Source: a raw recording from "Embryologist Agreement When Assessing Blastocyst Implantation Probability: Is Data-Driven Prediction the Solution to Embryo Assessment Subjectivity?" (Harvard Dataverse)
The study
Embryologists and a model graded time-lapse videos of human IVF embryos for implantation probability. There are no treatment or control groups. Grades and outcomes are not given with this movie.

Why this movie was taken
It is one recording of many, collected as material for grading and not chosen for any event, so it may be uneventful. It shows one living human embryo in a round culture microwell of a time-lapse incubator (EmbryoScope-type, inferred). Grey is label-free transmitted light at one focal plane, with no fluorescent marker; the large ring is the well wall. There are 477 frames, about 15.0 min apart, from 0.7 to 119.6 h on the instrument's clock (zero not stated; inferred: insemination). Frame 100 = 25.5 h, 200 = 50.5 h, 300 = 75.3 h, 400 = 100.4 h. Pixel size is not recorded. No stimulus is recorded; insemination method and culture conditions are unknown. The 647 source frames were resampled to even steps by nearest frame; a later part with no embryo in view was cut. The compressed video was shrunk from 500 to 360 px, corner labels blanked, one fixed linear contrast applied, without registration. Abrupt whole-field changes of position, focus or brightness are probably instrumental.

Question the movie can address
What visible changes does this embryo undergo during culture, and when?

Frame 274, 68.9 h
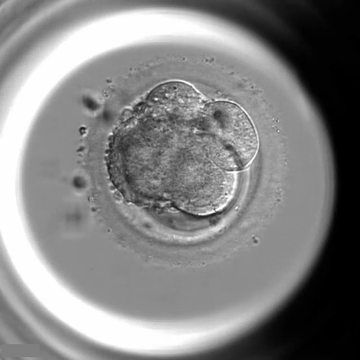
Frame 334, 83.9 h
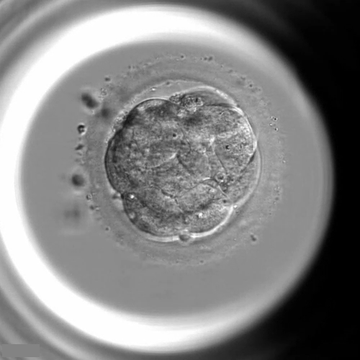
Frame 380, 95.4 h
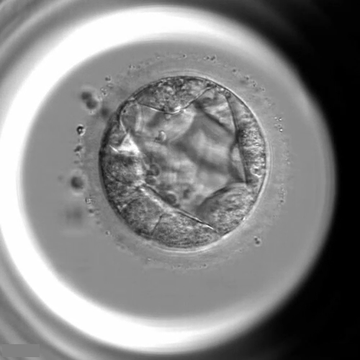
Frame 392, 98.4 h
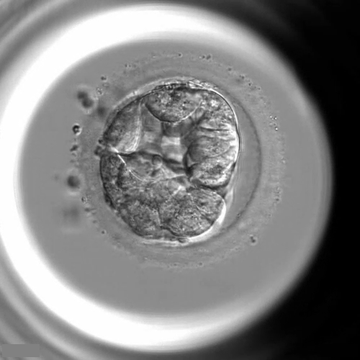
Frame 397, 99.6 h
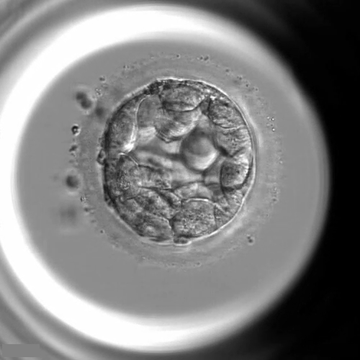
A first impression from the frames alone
A very large smooth profile dominates a many-cell embryo, then borders appear across it within about an hour. Seen: at 75.4 h most of the embryo looks like one mass with a single cell beside it. At 78.6 h the central smooth profile is nearly as wide as a two-cell-stage blastomere, while small cells lie around it. By 82.4-83.9 h angular borders cross that region. Inference: either several cells compacted so tightly that their borders vanished and then partly decompacted, or a large blastomere, possibly multinucleate after failed cytokinesis, became divided into cells late. Overlap could mimic either. The second reading would matter because the resulting cells could carry abnormal chromosome content into the blastocyst.

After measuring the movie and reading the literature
Apparent giant cell is probably a compacted cluster
A smooth patch that looks like one giant cell in a three-day-old human embryo is most likely several ordinary cells pressed together, because cell borders are visible in the same place before and partway through the period; a brief joining of two of those cells could not be ruled out.

What cannot be tested comes first. This is one embryo at one focal plane with no membrane or nuclear marker. Borders cannot be followed through frames 311-327, and nuclei cannot be counted.

Human embryos at about 8 to 16 cells compact: neighbours flatten together and their borders become hard to see. The first reader saw a large smooth region at 75-82 h and proposed either compaction or one oversized cell divided late.

The smooth region is there. At 79.1 h it fits an ellipse of 109 x 115 px, larger than a 100 px 4-cell blastomere from the same movie. But it was not smooth throughout. At about 73 h, separate cells fill the area in 4 of 4 frames, including a round 80 px cell, the size expected at the 8-cell stage. Borders then fade. Between 76.3 and 77.8 h, in stills the reader was not shown, a border separates a right-hand cell from the left mass in 7 of 7 frames (darkest line -35 to -52, against -15 to -22 at frames 296-303). A cleft also crosses the left mass in 6 of 6 frames from 304 to 309. I infer that the 80 px cell divided. The right-hand cell then overlaps the left mass, so the later outline is composite. Thin borders reappear from frames 327-329 and are plain by 335-342.

Several measurements do not help my reading. One control box, beside granules, is as dark as the cleft. The line test misses the borders visible at 328-334, and line density hardly changes in this movie. The border/texture ratio is low even when large cells are plainly separate. At frame 309 the left mass is 100 px, and its cleft is undetectable at 311-320. The claim therefore rests mainly on the images.

Two of three other movies lose and regain borders over most of the embryo, in both measures; the third keeps distinct cells and stays flat. This makes fading borders a poor sign of failed cytokinesis in these embryos.

Single-plane projection contributes to the 'giant' outline, and compression could hide thin borders. Defocus and drift are unlikely.

The record does not mention the event; the source paper was not found. The nearest paper opened, PMC9883889, describes decompaction and recompaction in 59.8% of 281 morulae, 28.5% of these with division. Nothing biological is left as new.

Conclusion: early partial compaction, interrupted around a division, with overlap; about 85% likely. Compaction as the cause is inferred. Brief fusion of a pair in the left mass (about 5%) is not excluded.

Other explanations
1. One giant, perhaps multinucleate cell after failed cytokinesis: about 4%. For: smooth rim, 112 px. Against: borders cross the region before and during the period. Nuclei untested: one faint disc at frame 298 is weak evidence.
2. Fusion, or incomplete division, of a pair inside the left mass followed by re-division: about 5%. For: cleft at 304-309 then lost; 100 px size. Against: borders fade and return the same way in 2 of 3 other embryos, over most of the embryo.
3. Overlap in projection without compaction: about 5%. It does contribute, since the right-hand cell overlaps the left mass from frame 311. It explains less well the flattened, tightly joined cells at frames 335-342.
4. Focus, compression or display: about 1%. In the main movie fine texture is 9.1-9.6 in every 10-frame mean from 275 to 344 and the outside region shifts at most 2.6 px; video compression could still hide thin borders.

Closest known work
Nearest: PMC9883889 (opened). Same: time-lapse at 15 min; compaction defined as loss of visible boundaries between three or more neighbouring blastomeres, decompaction as blastomeres becoming visible again; 59.8% (168 of 281) of morulae did this, 28.5% of those with cell division; compaction began at about 79-80 h in fully compacting embryos. Differs: 5-7 focal planes, cohort statistics, no pseudo-giant-cell case described in the passages read. Left as new: only the illustration that a single still can mimic a giant cell.
PMC6955590 (opened): compaction scored when cell boundaries become unclear. PMC9356443 (opened): reverse cleavage (fusion or failed cytokinesis) before 8 cells; the rival process. PMC7571684, PMC6521525 and PMC10158982, all opened: background only.

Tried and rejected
Border/texture ratio as a measure of border loss in the main movie: rejected, because it is also low when large cells are plainly separate. Line density: little change in the main movie, useful only in YRTF_361 and CDYK_1028. Sliding seam minimum: picks up granules and rims; replaced by a check, where one of two control boxes also failed because of granules. Ellipse fits to the 2-cell blastomere dropped. Search for multiple nuclei: inconclusive. Drift and defocus: not supported.

